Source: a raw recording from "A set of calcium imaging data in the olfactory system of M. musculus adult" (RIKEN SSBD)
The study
A collection of two-photon GCaMP recordings from living adult mice, covering olfactory sensory neurons (cell bodies and axon terminals) and mitral/tufted cell dendrites in olfactory bulb glomeruli, under controlled nasal airflow and odor presentation. Series vary airflow rate, odor, dilution, and periodic versus continuous flow.

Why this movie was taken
It is one trial (field posterior1, trial 2) of the airflow-rate series, with nasal airflow at rate 300 (probably mL/min); the caption lists no odor. GCaMP (variant not recorded) is in mitral/tufted cell dendrites and reports calcium. Both panels show the same 509 x 509 µm field, 1.99 µm per pixel. Left: fluorescence, gray, fixed contrast. Right: dF/F against the 0-9 s mean, blurred by 4 µm: black no change, red +30%, yellow +80%, white +150% or more, blue -25%, cyan -50%. There are 104 frames 0.429 s apart, 0.0 to 44.2 s, as a 3-frame running mean. Stimulus times are not recorded; onset near 13 s is inferred from sampled trials of the series, and the offset is not given. There is no motion or bleaching correction, the scan cannot resolve sniffs, and fast flicker or banding may be aliasing.

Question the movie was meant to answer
Does mitral/tufted dendrite calcium change around the time of nasal airflow in this field, and if so where, when and in which direction?

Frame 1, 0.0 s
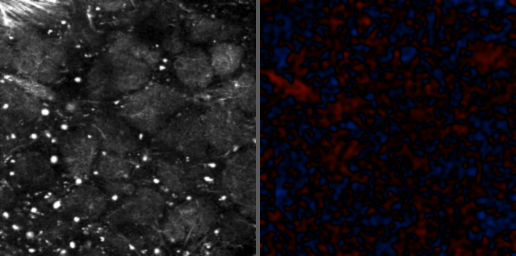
The mitral and tufted cells, the bulb's output neurons, are at rest here, with only weak, patchy calcium fluctuation in their dendrites. Each cell typically sends one apical dendrite into a single glomerulus, where its tuft receives glutamate from sensory axons that share one odorant receptor. The rounded, faintly fluorescent territories, tens of micrometres to about 100 µm across and separated by darker borders, are probably these glomeruli, filled with GCaMP-labelled tufts. The darker borders probably hold periglomerular and other juxtaglomerular cells, whose inhibition can limit or suppress the tufts.

Many olfactory sensory neurons are known to respond to mechanical force as well as odor, so airflow alone might excite some glomeruli, while lateral inhibition or reduced ongoing input could lower calcium in others. This trial tests that, with flow expected near 13 s.

At this moment, small rises and falls are intermingled, and no glomerulus stands out as a uniformly active unit. The slight rises in a fibrous strip at one edge and around a small, brighter glomerulus could be spontaneous or breathing-driven activity, but slight tissue movement could also produce them. The compact bright spots may be autofluorescent deposits or labelled processes, so their brightness alone does not indicate high calcium.

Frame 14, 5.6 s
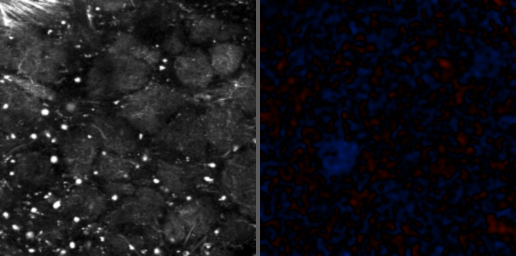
The tufts of one glomerulus lose calcium together before the expected airflow, so this glomerulus was probably active at rest. This territory, about 70 µm wide and left of the field's centre, sits a few percent above its mean until about 3.4 s, then falls below it over the next second and is about 5-6% low at 4.7-5.6 s. Because the reference mean covers 0-9 s, this is a drop from a higher to a lower ongoing level, not proof of inhibition below rest.

The fall fills a glomerulus and stops near its border, which is hard to explain by tissue shift. Sister mitral/tufted cells are known to share sensory input and be coupled within the glomerulus, so they would decline together. Weaker sensory drive or stronger periglomerular inhibition could be responsible.

A glomerulus to its right dips briefly and weakly, and the small, brighter glomerulus at upper right is also about 4% low at 4.7-5.6 s, so more than one glomerulus is fluctuating. The fibrous strip instead flips sign, and bright spots show paired gains and losses, favouring movement there.

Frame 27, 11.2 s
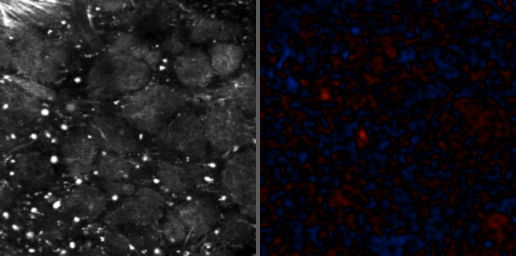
The glomerulus that lost calcium at 5.6 s is fluctuating, not settling at a lower level, so my earlier reading of a drop between two ongoing levels was too strong. Its tufts are back near their mean at 6.4 s, low again at 7.3 s, modestly above it at 8.6-9.4 s, and indistinct by 11.2 s. The sister tufts still change together, probably because shared sensory drive waxes and wanes; breathing-locked activity aliased by the slow scan could also produce such swings.

Neighbouring glomeruli do not follow in step: the one to its right is slightly raised at 7.3 s while this one is low, and a glomerulus above brightens weakly around 10.3 s. That argues against one bulb-wide signal.

A fibre at upper left stays dimmed from 8.6 s, probably through slight focus drift. The two small spots at 11.2 s could be active processes or movement. With airflow still expected later, a convincing response must exceed these weak swings.

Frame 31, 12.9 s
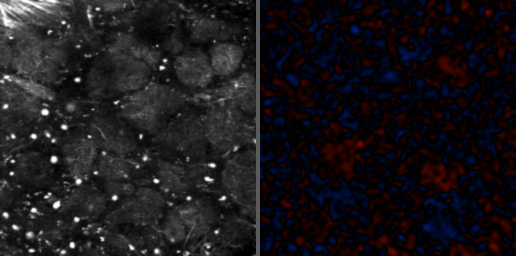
Individual glomeruli are changing calcium separately, some up and some down, so there is still no field-wide response at the edge of the expected airflow onset. Tufts in a glomerulus right of centre and lower in the field rise by 12.0 s and stay raised at 12.9 s. Those in the round glomerulus at upper right rise over the same interval, while its small, brighter neighbour dips at 12.0 s and recovers. The fluctuating glomerulus left of centre begins to rise at 12.4 s, whereas part of the bottom-right glomerulus sits slightly below its mean and the corner territory beyond it loses its earlier rise.

Opposite signs across a shared border suggest separate receptor-specific inputs, with lateral inhibition possible but untested; whole-field movement fits poorly. All changes are only about 3-6%, the size of the earlier swings. The three-frame averaging blurs timing and exaggerates persistence, so these could be ongoing or breathing-linked activity, or the first trace of airflow. Only continued growth would separate these.

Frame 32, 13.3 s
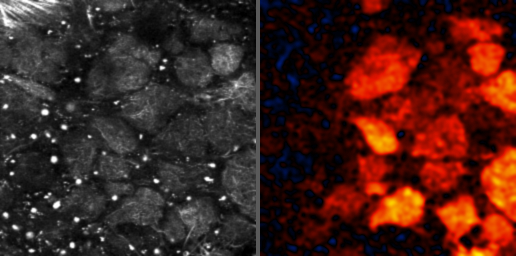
Many glomeruli have now been driven at once: within one frame step, mitral/tufted calcium jumps in more than ten of them, mostly in the centre and right of the field. Most gain roughly 20-55%, far above the earlier swings of about 5%, and averaging probably understates the step. The timing fits airflow onset. Tufts fill with signal to sharp borders while bright spots stay in place, so this is calcium entry, not movement.

Probably, force-sensitive sensory axons release glutamate together, depolarizing sister tufts and opening NMDA receptors and voltage-gated calcium channels; trace odor in the air is an alternative.

Recruitment is selective. The far left side stays near baseline, and the round upper-right glomerulus barely responds beside its strongly active small neighbour, suggesting inputs of differing sensitivity. The bottom-right glomerulus, part of which had dipped, rises strongly, while the fluctuating one left of centre hardly changes, so the weak changes at 12.9 s did not predict this response. No glomerulus is clearly suppressed yet.

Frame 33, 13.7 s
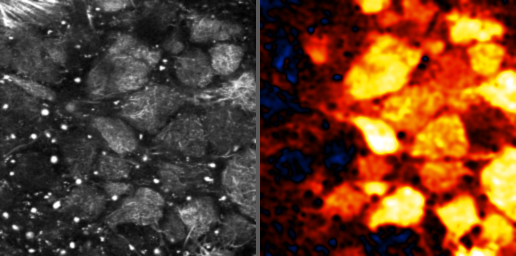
The airflow-timed excitation is still building: the calcium signal roughly doubles in the glomeruli that led at 13.3 s, with the slanted central one now near +150% at its core and the large one above it close to +90%. Their ranking mostly holds, as expected if each set of sister tufts scales with its own sensory input. The three-frame average would spread an abrupt step across several frames, so this climb does not prove a slow ramp.

Weaker glomeruli now join, including a small one at upper left and the round upper-right one, so that one was less responsive rather than silent. The diffuse rise between glomeruli could be surrounding dendrites or out-of-focus light.

Suppression may be starting too. Two neighbouring territories left of centre, including the fluctuating glomerulus, fall a few percent below their means beside strongly excited tufts, but the fluctuating one has gone this low before, so this step alone is not convincing. Lateral inhibition through short-axon and periglomerular cells is plausible, especially where ongoing activity can be lowered; lost sensory drive remains possible. The weaker dips along the left edge are also only a few percent, and were partly present earlier.

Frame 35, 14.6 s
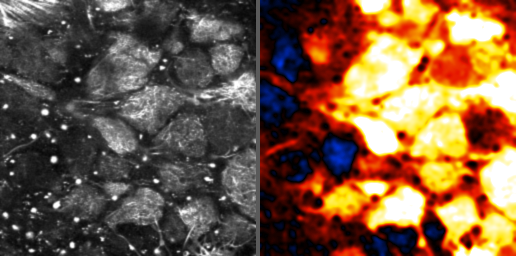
Excitation and suppression are strengthening side by side. Many driven glomeruli now reach about +150% or more, the display ceiling, so further growth there is hidden. The fluctuating glomerulus left of centre is now about 13-15% down across its outline, twice the depth of its earlier swings, and two left-edge territories have fallen 7-10%. The left-edge dips are therefore more than leftover baseline fluctuation; two territories at the bottom are at most a few percent down, and one of them was slightly low before onset. Tufts at the left were probably active at rest and lost calcium as inhibition rose or sensory drive fell; slow GCaMP decay would also delay the fall, so its lag does not measure an inhibitory delay.

The earlier ranking is breaking down: the broad central glomerulus catches up, while the round upper-right one's small neighbour peaks near +95% at 14.2 s and has already lost about a fifth of that, perhaps through adaptation or local inhibition. A glomerulus at right stays near baseline amid active ones, although stray light could mask a small drop. Thin processes between glomeruli also brighten, probably as calcium rises in dendritic shafts.

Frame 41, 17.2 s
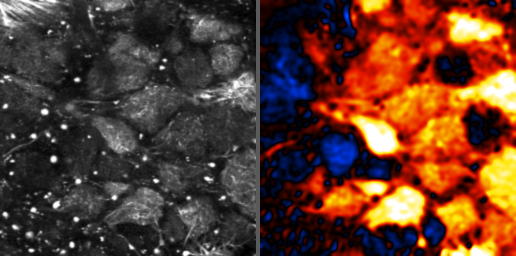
The excitation is now relaxing at a different rate in each glomerulus, while suppression persists and spreads. The large upper-central glomerulus falls from about +135% to roughly +40%, and the broad central one follows more slowly. The slanted one stays near the display ceiling, so a small loss there would be hidden. The round upper-right glomerulus is back near its mean by 15.9 s while several neighbours are still high, so its response was brief and not just their stray light.

Such unequal decay suggests glomerulus-specific adaptation: sensory axons may fire less, or presynaptic and periglomerular inhibition may cut their drive. The end of airflow alone fits less well, because the left-edge dips widen, the fluctuating glomerulus deepens to about 17% down, and a small territory beside it crosses from weak gain to a loss of about 6%. The bright fibre between the left-edge territories dims more than they do, while a bright structure at the bottom edge appears at its side of the field, so a slight shift in focus contributes there. The quiet right-hand glomerulus falls back to its mean as its surroundings dim, so its earlier small rise was probably their stray light.

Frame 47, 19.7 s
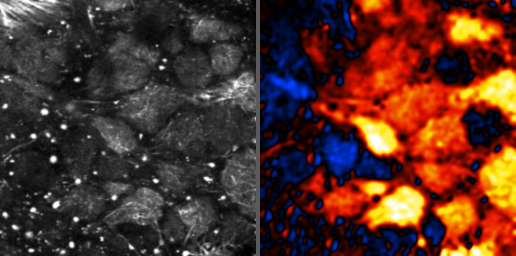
Excitation keeps fading in the centre, but several glomeruli at the right and bottom regain calcium, so the driven glomeruli are probably adapting under input that continues and fluctuates. The slanted central glomerulus comes off the display ceiling from about 18 s, exposing a decline that may have begun unseen. The broad central and large upper-central ones slip further, to roughly +40% and +30%. Meanwhile the large glomerulus near the bottom, the right-edge one and the bottom-right one dip around 18.4 s and rise again by 19.3-19.7 s, to about +125%, +85% and +65%. Signals this high and renewed more than six seconds after onset suggest ongoing sensory release or regenerative activity among coupled sister tufts, because GCaMP decay alone could not raise them.

Suppression does not shrink in parallel. The glomerulus left of centre stays about 17% down, and its small neighbour deepens to about 9% across its whole outline. Sustained local inhibition or lost sensory drive could explain this. The upper left-edge territory partly recovers, however, leaving mainly a fibre-like band that may reflect focus drift, so "spreads" no longer fits everywhere. The round upper-right glomerulus is now at or just below its mean.

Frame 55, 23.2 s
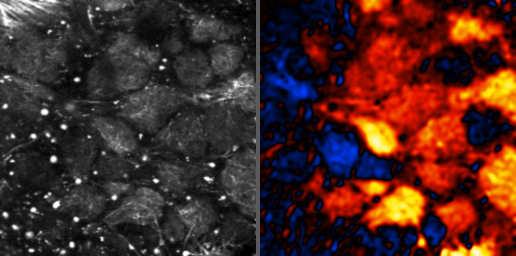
The driven glomeruli are now waxing and waning about every 3 s, so the rebound seen here is one peak of a repeating cycle rather than a single burst of renewed input. Tufts of the broad central glomerulus and its neighbour to the lower right, after a small peak near 18.7 s, regain calcium to about +55% around 21.5-22.3 s, then fall back to +30-35% by 23.2 s. The large upper-central glomerulus peaks slightly earlier. The large bottom, bottom-right and right-edge ones run nearly opposite: high near 19.7 s, low near 21.2 s and high again near 22.6 s.

Within a single glomerulus, the rows scanned later peak later, by about 2.5 s over the height of the field. A true 3 s wave would not do this, whereas a rhythm near 2 Hz sampled once every 0.429 s would. The tufts are therefore probably following a faster input, such as pulsed airflow or breathing, which runs at 2-4 Hz in anesthetized mice [PMC7378796]. Glomeruli on the same rows still differ by roughly a third of a cycle, so each probably peaks at its own phase of that rhythm. My picture of simple adaptation is therefore incomplete.

Beneath the cycle, the slanted glomerulus and the large bottom one keep relaxing, yet remain near +85-95% at 23.2 s. The suppressed glomerulus left of centre stays about 15-18% down, and its small neighbour about 11%, so their inhibition, or loss of drive, hardly follows the cycle.

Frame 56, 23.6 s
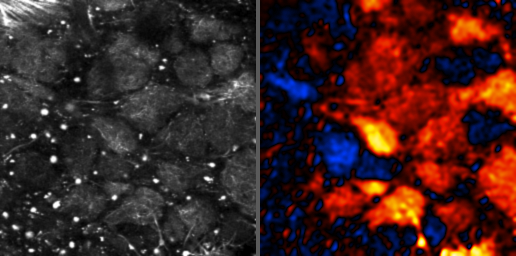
Many driven glomeruli now lose calcium together, whatever their place in the 3 s cycle, so their common drive has probably weakened or stopped. The fall had begun by 23.2 s and steepens here. In one frame step, the large glomerulus near the bottom falls from about +85% to +60%, the right-edge one from about +65% to +40%, and the bottom-right one roughly halves. With three-frame averaging, the underlying fall was probably sharper. Coming about 10 s after onset, this could be airflow ending, but for the bottom and right-edge glomeruli the cycle was due to fall anyway, so the next frames must show whether it recovers.

The drop is uneven: the slanted glomerulus keeps a strong core near +85%, and the small one above the large bottom glomerulus barely changes. A process leaving that bottom glomerulus brightens as its tuft dims, probably a dendritic shaft carrying spike-driven calcium, though slight focus drift is possible.

Suppression holds in the centre but begins to lift at the left edge. The glomerulus left of centre stays about 18% down and its small neighbour about 8%, and the quiet right-hand territory stays a few percent low, while the left-edge territories climb to within about 2-5% of their means. The round upper-right glomerulus's once-active small neighbour now falls below its mean.

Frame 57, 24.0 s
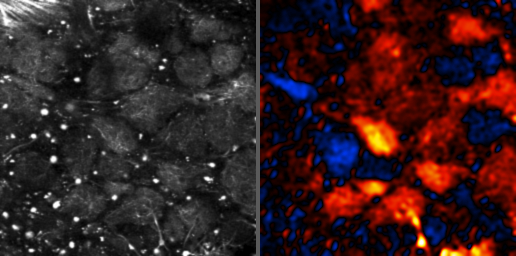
Most driven glomeruli keep losing calcium, so the weakening of their drive now outlasts a single frame. The large glomerulus near the bottom falls to about +33%, the right-edge one to about +17%, and the bottom-right one nears its mean. The broad central glomerulus, which the 3 s cycle should now be raising, drops to about +11% instead. Airflow ending fits better now, but three-frame averaging can spread one sharp fall over these frames, so a brief lull is not excluded.

Two glomeruli do not follow: the one between the broad central and bottom-right glomeruli rises from about +27% to +34% across its outline, and the one left of the large bottom glomerulus holds near +30%. For the first, this is when its own cycle should rise, so it may still be following a rhythmic input; release from inhibition as neighbours quieten, or an offset-timed input, could also do this. The slanted glomerulus loses about 15 points with the others, to about +65%.

Suppression persists left of centre, at about 16%, and deepens in the upper-right pair, but the left-edge territories now cross above their means. A gap beside the right-edge glomerulus also drops below its mean, perhaps partly because neighbouring stray light fades.

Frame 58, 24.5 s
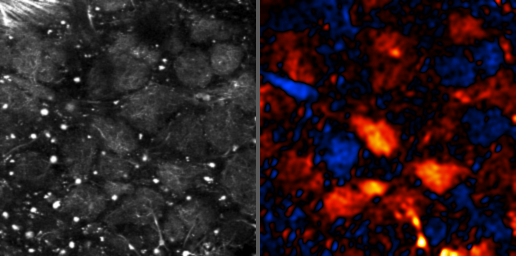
Most of the driven glomeruli are now approaching their pre-airflow calcium, so their sensory drive has probably stopped rather than paused. Tufts of the broad central glomerulus lose their coherent signal without the rise their 3 s cycle was due to make, the right-edge one is at about +7%, and the large one near the bottom drops to about +20%. The steepest part of the fall spans about three frames, so one abrupt end of input, smoothed by averaging and GCaMP decay, could explain it.

The exceptions persist. The glomerulus between the broad central and bottom-right ones climbs to about +40% across its outline, and the one left of the large bottom glomerulus stays near +30%, so their input or inhibition differs. Territories on the left side also gain about 10%, perhaps from fading inhibition. The slanted glomerulus slips to roughly +50%.

Suppression is no longer uniform: the small neighbour of the fluctuating glomerulus reaches its mean, while the fluctuating one is still about 14% low. The process leaving the bottom glomerulus remains bright as its tuft fades, making focus drift more plausible there.

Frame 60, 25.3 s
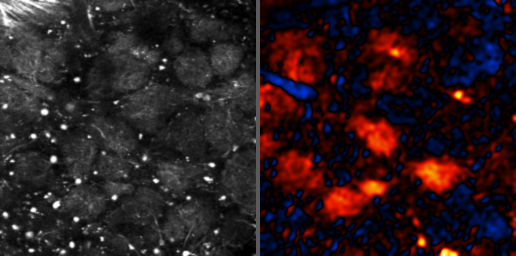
Suppression is now lifting as excitation dies away, so the inhibition or lost drive behind it was probably tied to airflow. The fluctuating glomerulus left of centre, about 17% down through most of the response, is only about 5% low at 24.9 s and at its mean by 25.3 s. The quiet right-hand territory also recovers, while the upper-right pair does not recover together: its inner member is nearly back, but its small outer one sinks to about 9% down. Recovery left of centre follows the shared drop by roughly 1-2 s, consistent with inhibition outlasting its drive or with slow GCaMP recovery; returning ongoing input would look the same.

Left-side territories, including ones suppressed during the response, now sit about 10-18% above their means, perhaps a rebound from inhibition. The nearby fibre stays dimmed throughout, supporting focus drift there.

The right-edge glomerulus fades nearly to its mean and the broad central one is at its mean. The slanted one keeps slipping, to about +35%, but the one between the broad central and bottom-right glomeruli holds near +40%. The process leaving the large bottom glomerulus loses about half its signal, weakening my focus-drift reading: its shaft calcium may simply be clearing later.

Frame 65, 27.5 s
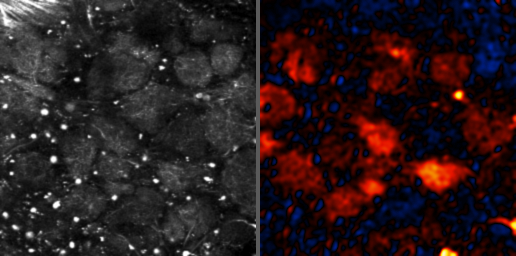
The bulb is settling after airflow, but glomeruli reset at their own pace, and some tufts that had been below their means now overshoot. Of the upper-right pair, the one nearer the centre climbs from just below its mean at 25.3 s to about +10% by 27.0-27.5 s, filling its round outline, while its neighbour stays about 10% low. The quiet right-hand glomerulus, which had sat at or slightly below its mean during the response, rises to about +10% too, and the fluctuating glomerulus left of centre reaches about +7%. Rebound from fading inhibition or returning breathing-linked drive could explain this; a common signal would not spare the neighbour.

The glomerulus left of the large bottom one, and the small one above it, keep losing calcium, whereas the slanted one slips only slightly. The one between the broad central and bottom-right glomeruli dips to about +34% and is back near +40% by 27.0-27.5 s, so it is probably still receiving input or recurrent tuft excitation, since GCaMP decay alone should only have lowered it.

A compact spot below the upper-right pair roughly doubles its brightness from 25.3 to 27.5 s with no matching change in the tufts; it could be a single cell or process, or a structure moving into focus. The long-dimmed upper-left fibre recovers as a thin process appears at bottom right, so a focus shift may contribute to the weakest rises.

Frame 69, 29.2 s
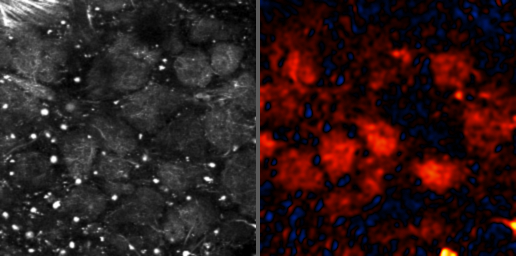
The tufts of the fluctuating glomerulus left of centre, suppressed during airflow, now become clearly active. Their calcium is only about 10% above its mean at 28.3 s, then climbs through 28.8 s to roughly +25% at 29.2 s across the whole outline, more than its pre-airflow swings. This comes several seconds after suppression lifted, so rebound as inhibition fades is possible, but returning breathing-linked drive or activity arising within the bulb is at least as likely; in rats, much spontaneous activity persists when the olfactory nerve is blocked [PMC3166066]. Focus drift fits poorly, because its slanted neighbour holds nearly steady and the bottom-right process does not change abruptly.

Other glomeruli move in different directions. The long-lasting one between the broad central and bottom-right glomeruli declines, to about +30%, so its prolonged input or recurrent excitation may be waning. The one left of the large bottom glomerulus and the small one above it keep fading, and the left-edge territory loses its distinct outline. The right-hand glomerulus that stayed quiet during airflow keeps its weak gain of about 13%, while the still-suppressed member of the upper-right pair recovers to its mean, so inhibition there simply lasted longer than in its neighbour.

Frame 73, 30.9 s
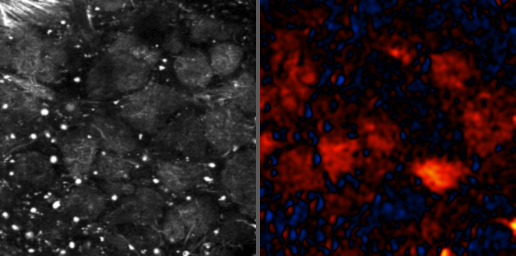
The glomerulus between the broad central and bottom-right ones is being driven again, so my reading at 29.2 s that its activity was waning was premature. Its tufts regain calcium from about +30% to +40% by 30.5 s across the whole outline, then ease slightly. This is its third peak since airflow faded, after those near 24.9 and 27.7 s, and the spacing of about 2.8 s resembles its cycle during the response. New calcium entry is needed, since slow GCaMP decay cannot raise the signal; a persisting breathing-linked input, slowed by the same sampling effect, is the simplest source, with recurrent excitation among sister tufts as an alternative.

Meanwhile the slanted glomerulus, nearly steady until 29.6 s, loses about half its remaining signal by 30.9 s, and the small one above the large bottom glomerulus approaches its mean. The fluctuating glomerulus beside them peaks near +29% at 29.6 s and eases to about +21%, still well above its earlier swings, so its renewed activity outlasts a brief transient and favours returning input over rebound.

Weak upper-left signals also fade. Such opposite changes in near neighbours argue against a shared focus shift and suggest that each glomerulus is following its own input again.

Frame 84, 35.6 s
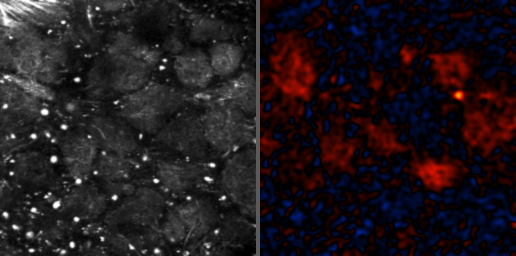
The last strong activity is winding down, while the weak activity that remains shifts between glomeruli. The long-lasting glomerulus between the broad central and bottom-right ones falls from about +36% to +16% by 34.8 s and is near +20% at 35.6 s, so its renewed sensory release or recurrent tuft excitation is waning without fully stopping. The fluctuating glomerulus left of centre holds near +20% until about 32.6 s, then fades to roughly +10%; its activity was a bout of several seconds, and late rebound is possible again.

Their neighbours do not follow. The slanted glomerulus fades, regains a little calcium at 34.8 s and slips again, while part of the upper-left territory dims around 33.5 s, then fills its outline at about +12-15%. Separate spontaneous or breathing-linked inputs probably drive these changes. The broad central glomerulus sits slightly below its mean, perhaps through residual inhibition or bleaching.

The bottom-right process disappears between 33.9 and 34.8 s, so a small focus shift may contribute to the weakest changes then. The compact spot below the upper-right pair brightens a second time from 34.3 s, again without a matching change in the tufts.

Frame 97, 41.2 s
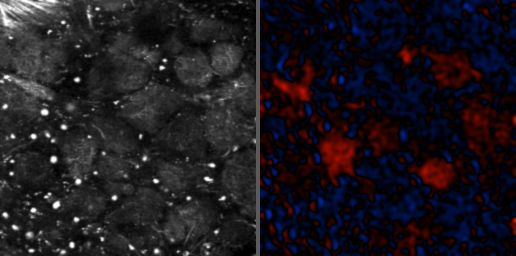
The glomeruli are back to separate, intermittent bouts of calcium, resembling ongoing input more than a leftover of the airflow response. The fluctuating glomerulus left of centre starts a second bout, rising from about +10% to a peak near +20% at 38.2 s, sagging to about +10% by 39.9 s and partly recovering. A repeat this late makes rebound from airflow inhibition less likely than returning spontaneous or breathing-linked drive.

On the right, the long-lasting glomerulus, the inner member of the upper-right pair and the right-hand territory between them lose most of their signal by about 39 s; the first two then partly regain it by 40.3 s, to about +10%. So the long-lasting one was not simply winding down, as I suggested at 35.6 s. A brief lull in shared input could explain this. The compact spot between them fades more gradually, from a peak at 36.5 s, and does not return. Its fading begins before the drop, so it is weak evidence for a focus shift.

The pair's outer member dips by about 5-7% at 39.5-40.3 s, and the upper-left territory shrinks to a fibre-like patch, possibly partly movement.

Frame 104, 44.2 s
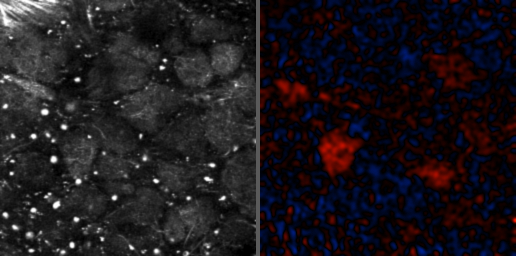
The glomeruli end the trial on separate, intermittent input. Tufts of the fluctuating glomerulus left of centre lose about a third of their signal between 41.6 and 42.5 s, regain it by 42.9 s and hold near +15%, so its second bout comes and goes. Its slanted neighbour is weakly raised during that dip, then fades as the bout resumes, and the strip along their border falls below its mean. Lateral inhibition could link them, but independent spontaneous or breathing-linked drive is enough.

On the right, the long-lasting glomerulus sinks from about +12% to +5% by 43.3 s and recovers by the end, while the right-hand territory fades. The upper-left outline refills briefly, then leaves a fibre-like band where slight movement may contribute.

All this is far weaker than the response from 13.3 s to about 24 s, when excitation was widespread but selective and a few left-side glomeruli were suppressed. That timing fits airflow, but this trial alone cannot separate mechanical drive from trace odor.

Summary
Mitral and tufted cells receive glutamate from sensory axons in glomeruli, where local interneurons can inhibit them. Sister tufts share one glomerulus's input, so their calcium tends to change together. Before 13 s, glomeruli showed only weak, separate swings of about 5%. At 13.3 s more than ten were excited within one frame step, mostly in the centre and right of the field; by 14.6 s many reached about +150% or more. A few, mainly on the left, fell clearly below their means from about 14 s, the deepest by about 17%. Excitation then decayed unequally, and from about 17 to 23 s most driven glomeruli also waxed and waned every 3 s or so. Later-scanned rows of a glomerulus peaked later, as expected if a rhythm near 2 Hz, such as pulsed airflow or breathing, was sampled too slowly. A largely shared drop from about 23.2 to 24.5 s suggests that the drive ended. Suppression lifted first at the left edge, by 24.0 s, then left of centre by 25.3 s and last in part of the upper right, and gave way to weak gains in some territories. One glomerulus stayed near +40% long after most others fell. From about 29 s, a few glomeruli showed separate, weaker bouts that continued to the end, probably spontaneous or breathing-linked.

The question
Yes: dendritic calcium changes sharply around the inferred onset, in both directions. Widespread excitation begins at 13.3 s and strengthens through 13.7-14.6 s; suppression is only hinted at by 13.7 s, is clear by 14.2-14.6 s and persists left of centre to 24.5 s. The calm 0-11.2 s frames show how far this exceeds baseline swings, and sharp glomerular borders with stationary bright spots exclude movement as the main cause. The movie answers where, when and in which direction clearly, but the link to airflow only partly. Stimulus times are unrecorded, this is one trial, and mechanical drive cannot be separated from trace odor. Percentages are probably underestimates, because the detector offset was not subtracted. Slow swings during the response are probably an alias of a faster rhythm, and late weak changes remain ambiguous because of focus drift and aliasing.

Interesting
1. The glomerulus left of centre fluctuates at rest, is suppressed by about 17% from about 14 to 25 s, then has bouts from 29 s. Airflow may inhibit ongoing activity or remove its drive. The suppression is clear; its mechanism is not. Imaging its sensory axon terminals alongside the tufts, then blocking GABA receptors locally, would separate the two.

2. Driven glomeruli on the same scan rows differ by roughly a third of a cycle in the 3 s swing, so each may follow a fast rhythm at its own phase. The glomerulus between the broad central and bottom-right ones keeps peaking at about 24.9, 27.7 and 30.5 s, after most others have fallen, so it may go on following breathing-linked input, with recurrent tuft excitation as an alternative. I am fairly sure of the aliasing during airflow and less sure that the late peaks share it. Imaging at 30 Hz or faster with nasal pressure recorded would test both.

3. Some responses reverse sign. The small, bright upper-right glomerulus rises to about +95% at 14.2 s, yet is below its mean by 23.6 s and about 11% down near 26 s; the suppressed glomerulus's small neighbour goes from about +50% to 11% down. Delayed inhibition is plausible, with moderate confidence. Silencing of short-axon cells, with sensory terminals imaged in the same glomeruli, would test it.

